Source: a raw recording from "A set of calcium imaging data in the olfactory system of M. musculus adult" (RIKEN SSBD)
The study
In vivo two-photon GCaMP imaging of sensory neurons, their axon terminals in glomeruli, and mitral/tufted (M/T) cells, comparing activity during nasal airflow (natural breathing, artificial sniffing or continuous flow) and during odors at several dilutions.

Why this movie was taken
It is one of many odor recordings, not chosen for what it shows. A living, tracheotomized adult mouse with GCaMP3 in M/T cells (dendrites in glomeruli, inferred) received valeraldehyde 1:100 (inferred) for 12 s under artificial sniffing, one cycle per 0.6 s (inferred). Onset at about 55 s, hence offset near 67 s, is inferred from signals in sampled trials, not recorded. Both panels show the same 390 x 24 µm strip, 0.66 µm per displayed pixel. Top: fluorescence, lightly smoothed. Bottom: dF/F against the 48-53 s mean, 4 µm blur: black no change, red +30%, yellow +80%, white +150% or more, blue -25%, cyan -50%. 284 frames, 0.098 s apart, each averaging 3 scans, cover 48.0-75.9 s of 81 s. Detector offset, motion and bleaching are uncorrected.

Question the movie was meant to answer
Does M/T fluorescence change around the odor exposure or with the sniff cycle and, if so, where and when?

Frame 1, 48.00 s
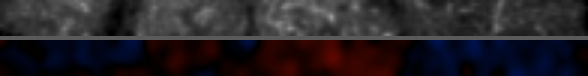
Mitral and tufted cells, the output neurons of the olfactory bulb, fill this strip with what are probably their apical dendritic tufts. Each principal cell normally sends one tuft into one glomerulus, where axons of sensory neurons sharing a single odorant receptor release glutamate onto it. Periglomerular and short-axon cells then shape that drive by inhibition within and between glomeruli. Depolarization and spiking let calcium into the dendrites and brighten GCaMP3, whose slow decay partly smooths events within each 0.6 s sniff. Because the mouse breathes through a tracheal tube, nasal airflow is set by the pump, and in other work airflow alone can drive sensory neurons, partly mechanically. The test is what valeraldehyde adds to that rhythm.

About 7 s before the inferred odor onset, the cells are at rest under sniffing. Tangled bright processes form several glomerulus-sized territories, parted by dark gaps that may be vessels or sparsely labelled borders. Calcium signal sits modestly above the pre-odor mean in the central territories and slightly below it in the flanking ones. This regional grouping would fit glomeruli at different points of spontaneous or sniff-driven activity, but one frame cannot separate that from tissue motion or noise.

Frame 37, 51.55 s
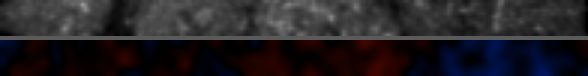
Before odor, M/T tufts in the central territory, about 90 µm wide and so plausibly one glomerulus, follow a rhythm with the period of the pump-driven airflow. Their calcium crests at 48.59, 49.18, 49.77 and 50.37 s, about 0.6 s apart, only 4-7% above the pre-odor mean, and falls 4-5% below it between crests. The crest due near 51.0 s fails, calcium sinks to about 9% below the mean at 51.35 s, and the rhythm then resumes. The likeliest cause is that each sniff excites this glomerulus's sensory axons, partly mechanically as known from other work (PMC8007577); the missed crest could reflect varying drive or inhibition.

The right flank runs at the same period but about half a cycle out of phase, swinging by about 4-5%. Its glomerulus probably receives airflow drive at another sniff phase, or is inhibited when the centre fires. The left flank and center-left carry almost no rhythm; the center-left drifts slowly instead, from about 6% above to 4% below the mean.

The rhythm changes sign at the dark border between territories while the dendrites keep their positions, so tissue motion is an unlikely cause.

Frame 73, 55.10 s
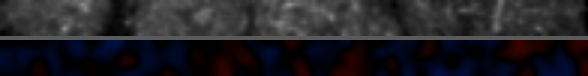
M/T tufts are still at baseline, but the airflow rhythm persists in two of the four territories. The central tufts crest about once per sniff, near 52.24, 53.42, 54.01 and 54.61 s, at 5-8% above the pre-odor mean, with one weak crest near 52.83 s and dips of 3-7% below the mean. The right flank again opposes them, cresting 3-5% above the mean while the centre is low. Such a lasting opposition fits glomeruli tied to different sniff phases; in other work M/T cells lock to sniffing without added odor, with tufted and mitral cells preferring different phases (PMC7378796).

The two territories to the left vary more slowly. The left flank and center-left rise together by about 3-6% between 53.3 and 53.9 s, then fade, which probably reflects spontaneous drive or varying inhibition rather than the sniff. Size varies from one sniff to the next, so small changes in drive or local inhibition also act on the rhythm.

At 55.10 s, near the inferred onset, every territory sits close to the mean. Valeraldehyde has evoked no visible response yet, which is unsurprising given odor delivery, receptor transduction and GCaMP3's rise time.

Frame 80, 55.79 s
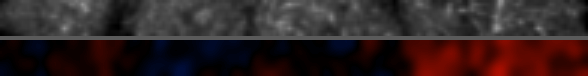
M/T cells in the right flank probably begin responding to valeraldehyde by 55.79 s. Their calcium first makes its usual small airflow crest, about 4% above the pre-odor mean near 55.5-55.6 s, then, instead of falling, reaches about 12% across the whole territory, stopping at the dark border with the centre. About one sniff earlier, at 55.20 s, these tufts were about 3% below the mean, and no earlier crest exceeded about 5%, so the airflow rhythm alone does not explain the rise. An odor-driven increase in glutamate from sensory axons would, but a spontaneous burst remains possible until later sniffs repeat it.

Up to this point the centre and right flank move in their usual opposition. The central tufts crest at about 6% at 55.20 s and fall to about 6% below the mean by 55.59 s, while the right flank does the reverse, so the airflow still sets the timing on which the odor arrives. The left flank and center-left stay within about 4% of the mean.

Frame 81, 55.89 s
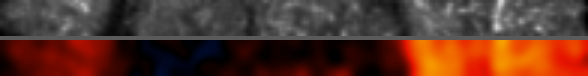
Mitral and tufted dendrites in the right flank now enter a steep, shared calcium rise, from about 12% to 45% above the pre-odor mean in about 0.1 s, with 50% or more in the stronger bands. That far exceeds any swing before odor, so valeraldehyde-evoked glutamate from sensory axons is now the likelier cause, and a spontaneous burst less likely. The territory, about 120 µm wide, brightens almost throughout and stops at the dark border, as expected if its sister cells share one receptor's input. In other work, gap junctions and glutamate spillover also help synchronize such tufts; two similarly tuned glomeruli remain possible here.

The left flank also rises, to about 14%, perhaps reflecting lower odor sensitivity or a later start. The tufts between the flanks stay near the mean, part of them slightly below, probably receiving little drive so far; inhibition cannot be judged yet. This selectivity, with processes holding their positions, makes whole-field axial motion a poor explanation.

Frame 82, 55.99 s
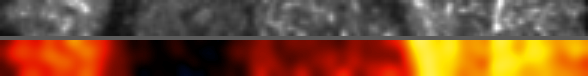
Valeraldehyde, if it is the cause, now recruits M/T tufts in a second territory and probably begins to recruit a third, so the response spreads in a staggered order rather than everywhere at once. The left flank's calcium climbs from about 14% to 39% above the pre-odor mean, close to where the right flank stood a frame earlier. That favors a later start over low sensitivity alone. In other work, glomeruli differ in latency within a sniff, reflecting receptor affinity and how quickly odor reaches their sensory neurons.

The right flank continues to about 73%, as expected from ongoing glutamate drive plus GCaMP3's slow rise. The central territory jumps from about 4% to 18%, twice its largest pre-odor crest, so airflow drive alone is no longer enough and odor drive is probably starting there too, about 0.1 s behind the left flank; one frame cannot settle it. The center-left tufts stay near the mean, and their silence between responding neighbors argues against whole-field motion or stray light as the main source.

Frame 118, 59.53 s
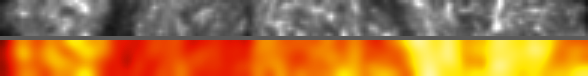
Valeraldehyde, if the timing holds, now drives M/T tufts in all four territories, and in three of them every sniff leaves its own calcium crest. The centre follows the left flank by about 0.1 s, passes 40% at 56.08 s, peaks near 90% above the pre-odor mean at 56.48 s, and then swings between about 35% and 60%. The right flank builds over three sniffs to about 125% at 57.27 s, the left flank to about 80%, and both then ease slightly. Flanks and centre now crest nearly together, the centre about 0.1 s before the right flank, although centre and right flank opposed each other before odor. Odor carried in on each inhalation therefore probably overrides the airflow-only timing. Receptor adaptation, sensory-terminal depression and periglomerular inhibition could each cause the sag after the first sniffs, which is steepest in the centre.

The center-left tufts lag. They creep to about 20% by 56.48 s, where stray light may contribute since the dark gaps brighten too, then step to about 50% by 57.5 s and settle near 40%. Less sensitive receptors or early inhibition could delay them. Their small sniff ripple is opposite to the flanks', as if inhibited while the neighbors are most active.

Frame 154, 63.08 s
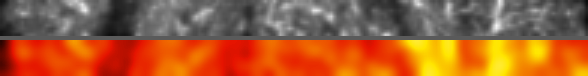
M/T tufts keep responding to each odor-laden sniff while valeraldehyde is presumably still flowing, but three of the four territories slowly lose drive. From 59.7 to 62.7 s the crests fall from about 110% to 99% above the pre-odor mean in the right flank, from about 71% to 64% in the left and from about 57% to 50% in the centre, and the troughs between them sink in parallel. The swing within one sniff, about 20-35 percentage points, stays much larger than this loss. Such a gradual decline probably reflects receptor adaptation, depression at sensory terminals, or sustained periglomerular inhibition; calcium alone cannot separate them.

The center-left tufts dip to about 35% around 61-62 s and recover to about 42% by 63 s, so uniform bleaching or a common focus drift does not easily explain the losses. Weaker, later input may adapt less. Their faint ripple stays opposite to the flanks', highest when those are lowest, which fits lateral inhibition or a different sniff phase.

In the right flank, a less responsive patch persists between two strong bands, leaving two similarly tuned glomeruli, or unequal tufts within one, both possible.

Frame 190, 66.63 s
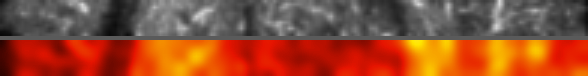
The M/T tufts' responses continue to diverge before the inferred odor offset near 67 s, while every sniff still drives both flanks and the centre. Right-flank crests ease from about 94% to 83% above the pre-odor mean, left-flank crests from about 60% to 52%, and central crests from about 47% to 40%. Averaged over whole sniffs, the centre loses the largest share, from about 40% to 30%. The center-left tufts, last to respond, do not decline: their sniff average creeps from about 42% to 45-48%, so they now exceed the centre and roughly equal the left flank, and they clearly exceed both only at sniff troughs such as the one at 66.63 s.

A shared drop in odor or uniform bleaching does not easily explain opposite trends. Receptor adaptation or depression at sensory terminals, differing among glomeruli, probably does. Fading neighbors might also inhibit the center-left tufts less through short-axon and periglomerular cells, in line with their ripple running opposite to the flanks', but this is a guess, and slow focus drift could contribute.

The flanks and centre lose much of each crest within one sniff, so the raised signal between crests means calcium keeps entering on every cycle.

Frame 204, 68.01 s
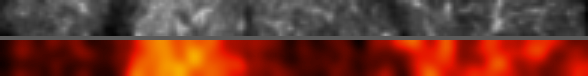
M/T tufts in the flanks and centre make two more sniff-timed crests and then lose drive together, probably because odor has left the airflow. The left flank crests at 66.83 and 67.42 s near 53%, with troughs near 25%; the right flank crests about 0.1 s later, at 66.93 and 67.52 s, near 80%, with a trough near 50%. The centre reaches only about 35% at 66.73 s and 33% at 67.42 s, slightly ahead of the right flank, as expected if glomeruli receive or shape their input at somewhat different sniff phases. Its next rise is only a shoulder near 16%. The flanks instead fall smoothly, halving about 0.4 s after their last crest, and by 68.01 s the left flank and centre are near 10% and the right flank near 28%, far below the previous trough.

The center-left tufts stay near 43-51% (about 55% in their core), with a small ripple that is highest when the flanks are low. Their persistence makes a common focus shift unlikely. Lingering odor, prolonged excitation or release from inhibition could sustain them.

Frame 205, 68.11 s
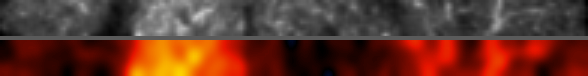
M/T tufts in the right flank keep losing calcium at about the time their next sniff-locked crest was due, roughly 0.6 s after the one at 67.52 s. Their stronger bands slip from about 30-40% to 25-30% above the pre-odor mean, and the far edge of the territory falls to about 10-15%. A missed crest fits valeraldehyde leaving the airflow better than an ordinary trough between sniffs, although a late crest remains possible. With little new glutamate drive, GCaMP3 would probably report the clearance of residual calcium.

The central tufts are now near the mean, with tiny spots just below it that are too small and brief to show inhibition. The left flank stays at about 5-10%.

The center-left tufts hold near 55-65%, perhaps slightly brighter than a frame ago. Slow indicator decay alone should make them fade, so calcium probably still enters, through lingering input, intrinsic excitation or release from inhibition.

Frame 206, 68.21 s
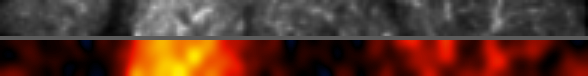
M/T tufts in the right flank still lack a new sniff-driven crest. Calcium in their stronger bands slips again, from about 25-30% to 20-25% above the pre-odor mean, and the far part of the territory falls to roughly 0-15%. With the expected crest now about 0.1 s overdue, a merely late one becomes less likely. Loss of valeraldehyde-evoked glutamate, with calcium clearing and GCaMP3 unbinding it, explains the smooth fall better, though one more cycle is needed.

The left flank and centre settle around the mean, with scattered spots slightly below it. These are too faint and patchy to count as post-odor inhibition.

The center-left tufts hold about 55-70% in their core, while their margin beside the centre dims slightly. That margin may belong to less strongly driven tufts, or may be losing stray light. The persistent core still points to continuing calcium entry confined to this glomerulus, whether from lingering input or intrinsic excitation.

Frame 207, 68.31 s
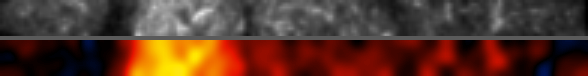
M/T tufts in the central territory gain a little calcium together, probably from a weak new input arriving after most of the odor drive has gone. Their signal moves from about 4% to 14% above the pre-odor mean in 0.1 s, across almost the whole glomerulus-sized territory. A step of 10 points is about a full trough-to-crest swing of the airflow rhythm before odor, though the level now exceeds those crests, which stayed below 9%; returning airflow drive is therefore plausible, with residual odor perhaps adding to it. It could also be the start of a crest due near 68.5-68.6 s if the odor-period timing continued. One frame cannot exclude a spontaneous fluctuation.

The left flank stays near the mean. The right flank keeps falling, to about 8-12% in its stronger bands, with one thick process near 20% and the far edge near the mean, so nothing shows inhibition. These different directions make a shared focus shift unlikely.

The center-left tufts hold at about 60%, and near 67% in their core, slightly brighter than before, so calcium entry probably continues there. Its cause remains unresolved.

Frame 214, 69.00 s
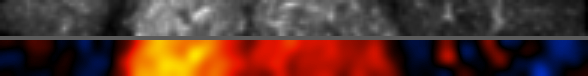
M/T tufts in the central territory are again probably following pump-driven airflow, now without a large odor response. Their calcium crests near 68.41 s at about 23% above the pre-odor mean, falls to about 7% by 68.80 s, then climbs back to about 24% by 69.00 s. These crests return to the point in the 0.6 s cycle where the centre crested before odor, about 0.2 s earlier than during it. That supports airflow drive over residual odor alone, yet the crests are about three times the pre-odor height, so the glomerulus now responds more strongly.

The center-left tufts brighten briefly to about 64% at 68.41 s, well above their level late in the odor, fall to 50% and return to about 56%, in step with the centre. The brief gain as the flanks go silent would fit release from lateral inhibition, with sniff-timed input riding on their sustained calcium.

The flanks produce no new crest comparable to those in odor, which strengthens the case for odor loss. The right flank settles near the mean, its far edge about 5% below, too little to establish post-odor suppression; one process there, probably a thicker dendrite, keeps about 7-16%. The left flank stays within about 5% of the mean.

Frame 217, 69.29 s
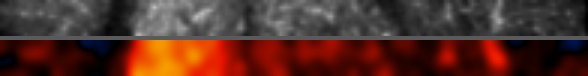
M/T tufts again gain calcium in opposition across the strip, probably because the pump's airflow drives glomeruli at different sniff phases. The central tufts hold their crest near 25% above the pre-odor mean until 69.10 s, about 0.7 s after the last one, then fall to about 14% by 69.29 s. The center-left tufts decline with them, from about 57% to 43%, still riding on sustained calcium.

As these fall, the left flank edges up to about 6%. The right flank rises mostly in the last 0.1 s: its tufts go from about 2% below the mean to about 8% above it, and the thick process climbs from about 7% to 24%. The low far edge recovers with them, so it was a sniff trough. The flanks' rise is small and is probably the airflow crest they showed before odor, at the same phase opposite to the centre. Sniff-linked axial motion fits less well, because the opposition is even within each territory and reverses at the dark border.

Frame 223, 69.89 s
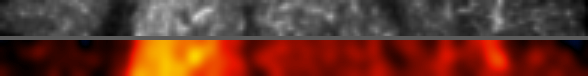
M/T tufts in the central territory complete another sniff-timed cycle, so returning airflow drive now rests on three successive crests about 0.6 s apart. Their calcium dips to about 11% above the pre-odor mean at 69.39 s, rises quickly to about 33% at 69.59-69.69 s, then falls to about 18%. The center-left tufts crest with them near 56%, still on sustained calcium, but recover by 69.89 s while the centre keeps falling, so the two glomeruli are not strictly coupled.

The right flank runs about half a cycle out of phase. Its tufts ease from about 9% to the mean at 69.59-69.69 s, then reach about 17% by 69.89 s, with the thick process near 33%. The left flank varies only weakly.

Different receptor latencies or inhibition could set these phases. The centre roughly halves in 0.2 s, which calcium clearance allows: the flanks fell as fast after their last odor crest, and in beating heart cells GCaMP3 fluorescence decays in about 0.22 s (PMC4630588). A contribution from axial motion is therefore possible but not needed.

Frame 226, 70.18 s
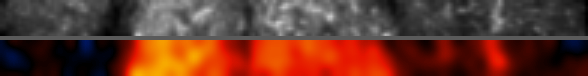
M/T tufts in the central territory fire a fourth sniff-timed calcium crest, their largest since the inferred odor offset. Calcium sinks to about 13% above the pre-odor mean at 69.98 s, then rises across the whole territory to about 35% by 70.18 s, about 0.5-0.6 s after the last crest. Crests have grown from about 23% to 35%, troughs have risen with them from about 7% to 13%, and all four crests exceed those before odor, which stayed below 9%. Recovery of the sensory input from adaptation, or waning inhibition, could strengthen airflow drive; residual odor explains the growth less easily, since it should be clearing.

The center-left tufts, which crested with the centre last cycle, now ease from about 53% to 48% as it rises, so their shared timing is loose.

The right flank again opposes the centre, falling from about 19% to 9%, and the left flank returns to the mean. That the flank's own crest has also grown, from about 9% to 19% in one sniff, suggests that airflow drive is recovering there too.

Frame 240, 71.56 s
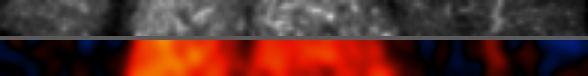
M/T tufts in the center-left territory begin to lose the sustained calcium left after the odor. It crests close to the centre's crest near 55% above the pre-odor mean at 70.77-70.87 s, then steps down through a weaker rise of about 45% to 39% by 71.56 s. Fading late input or intrinsic excitation would explain this, with calcium now cleared faster than it enters; one sniff trough could exaggerate the drop.

The central tufts keep their pump-timed rhythm, cresting at 70.18-70.28, 70.87 and 71.46 s near 35-37%, with troughs of about 16% at 70.58 s and 15% at 71.17 s. The crests no longer grow, so recovery from adaptation may have levelled off, but even the troughs now match or exceed the highest pre-odor crests, so the whole glomerulus carries more tonic drive than before odor.

The right flank does the opposite, reaching about 15% during both central dips and falling to about the mean by 71.56 s, its process from about 29% to 12%. Repeated opposition fits different sniff phases, as before odor. The left flank stays near the mean.

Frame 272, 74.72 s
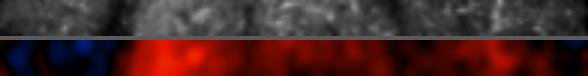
The center-left M/T tufts keep slowly losing the sustained calcium left after odor. Averaged over whole sniffs, their signal falls from about 37% above the pre-odor mean near 72 s to about 25-30% by 74.7 s, with sniff-timed crests such as 46% at 72.65 s and 35% at 74.22 s. This supports waning late input or intrinsic excitation, yet about 8 s after the inferred offset residual odor or continuing calcium entry still seems likely.

The centre keeps its rhythm through the whole interval, cresting about every 0.6 s at 72.06, 72.65, 73.24, 73.83 and 74.42 s. The crests shrink slightly, from about 35% to 29%, and the troughs from about 14% to 11%, so most of the strengthened drive persists, and only a slow decay shows. The low level at 74.22 and 74.72 s is a trough, not a loss of input.

The right flank opposes it on each cycle, at about 5-8% when the centre is low and 2-4% below the mean when it is high, its process between about 6% and 19%. The left flank stays near or just below the mean. This lasting opposition, in place before odor as well, points to glomeruli tied to different sniff phases.

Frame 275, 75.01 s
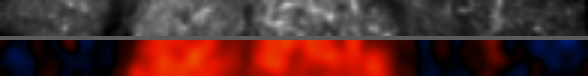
M/T tufts in the central territory mount another crest, probably as the next pump-driven sniff excites their sensory axons. Calcium eases to about 9% above the pre-odor mean at 74.82 s, then climbs across the whole glomerulus-sized territory to about 19% at 74.91 s and 29% at 75.01 s. This is the height of the crest one sniff before and a little below the 35-37% reached around 70-73 s, so airflow drive continues at a slowly declining strength.

The center-left tufts crest with the centre but gain less, moving from about 20% at 74.82 s to 29%. The level at 74.72 s, 23%, was therefore near a trough, though these values still sit far below the 64% reached just after the odor, so sustained calcium is clearing.

The right flank again opposes them, slipping from about 8% to the mean, its process from about 19% to 8%. The left flank stays slightly low. Opposite sniff phases fit best, since the same opposition was there before odor; sniff-linked axial motion could still add a little.

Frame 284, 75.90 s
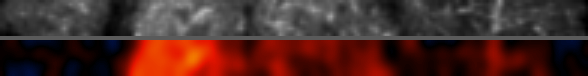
M/T tufts in the central territory complete one more pump-timed cycle, about 8-9 s after the inferred odor offset. Their calcium falls from about 29% above the pre-odor mean at 75.01 s to about 9% by 75.41 s, crests again near 29% at 75.60 s, about 0.6 s after the last crest, and drops to about 14% by 75.90 s. The trough is still as high as the tallest crests before odor, so the gain in drive has not fully worn off. The right flank again opposes them, gaining about 5-8 points during each central fall, its process reaching 15-18%, while the left flank stays near the mean.

The center-left tufts follow this cycle only loosely. They hold near 27-32% and end near 33% as the centre falls, a change of a few points that does not alter their slow decline since the odor. Brief spontaneous excitation, or weaker inhibition as the centre quiets, could lift them. Their independence makes uniform focus motion unlikely, and the centre's fall is no faster than the flanks' after odor, so calcium clearance alone can explain it.

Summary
Mitral/tufted (M/T) cells receive glutamate from sensory axons in glomeruli, normally one receptor type each; local interneurons shape that drive, and GCaMP3 reports the resulting dendritic calcium. From 48 to 55 s, the centre and right flank of four glomerulus-sized territories followed a weak 0.6 s rhythm in opposition, within about 9% of the pre-odor mean. Near the inferred onset the territories responded in sequence: right flank from 55.79 s, left flank by 55.9 s, centre by 56.0 s, and center-left mostly in the following second. During odor the flanks and centre crested on every sniff and nearly together; right-flank crests reached about 125% near 57.3 s. All three then declined, probably through adaptation, terminal depression or inhibition, while the center-left held and crept upward. After the last crest near 67.5 s the flanks lost most of their signal within a second, as expected if odor left. The centre returned to its pre-odor rhythm, opposed by the right flank, but with crests of 23-37%. The center-left rose briefly to about 64% at 68.4 s, then declined to about 30% by 75.90 s.

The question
Yes, M/T fluorescence changes both around the odor and with the sniff cycle. The flanks and centre rise between 55.8 and 56.5 s to about ten times their earlier swings, and the flanks fall from 67.5 to 68.3 s, about 12 s later. Timing cannot independently prove odor causation, because onset and offset were inferred from such signals, but three other recordings of this odor show the same course; here the onset comes about 0.6 s, one sniff, later. A 0.600 s rhythm runs through the whole movie. In the centre it swings by ±5% before odor, ±11% during it and ±10% after; in the right flank by ±4%, ±17% and ±5%; in the left flank by ±15% during odor and barely otherwise. The centre and right flank keep the same timing before and after odor, half a cycle apart; during odor the centre shifts about 0.2 s later to join the flanks. The pump signal was not recorded, so locking is inferred from this constant period and phase. Tissue sway at this period is below 0.1 µm and the rhythm reverses sharply at a territory border, so motion is an unlikely source.

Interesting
1. The center-left glomerulus, probably a single one, responds last, outlasts its neighbours by more than 8 s and rises briefly just as odor drive ends, in all four recordings. Its sniff ripple during odor is opposite to the flanks'. Release from lateral inhibition could explain both, but lingering odor and intrinsic excitation remain possible. Imaging sensory terminals and M/T tufts together, and blocking GABA receptors, would separate input from local circuits.

2. Recruitment is staggered in the same order in all four recordings: left flank 0.06-0.1 s, centre 0.1-0.2 s and center-left 0.5-0.9 s after the right flank. The order is therefore reproducible for this odor and dilution. Whether it encodes identity or concentration would need other dilutions and odors, with a recorded odor valve and pump.

3. After odor, the centre's airflow rhythm is at least twice as large as before, and its mean stays about 20% higher, while the right flank's rhythm hardly changes; the other three recordings show the same gain. Odor may leave a lasting, glomerulus-specific rise in airflow drive, or residual odor may persist there. Longer recordings, continuous flow, odor-free controls and a calcium-insensitive reference fluorophore would test this.

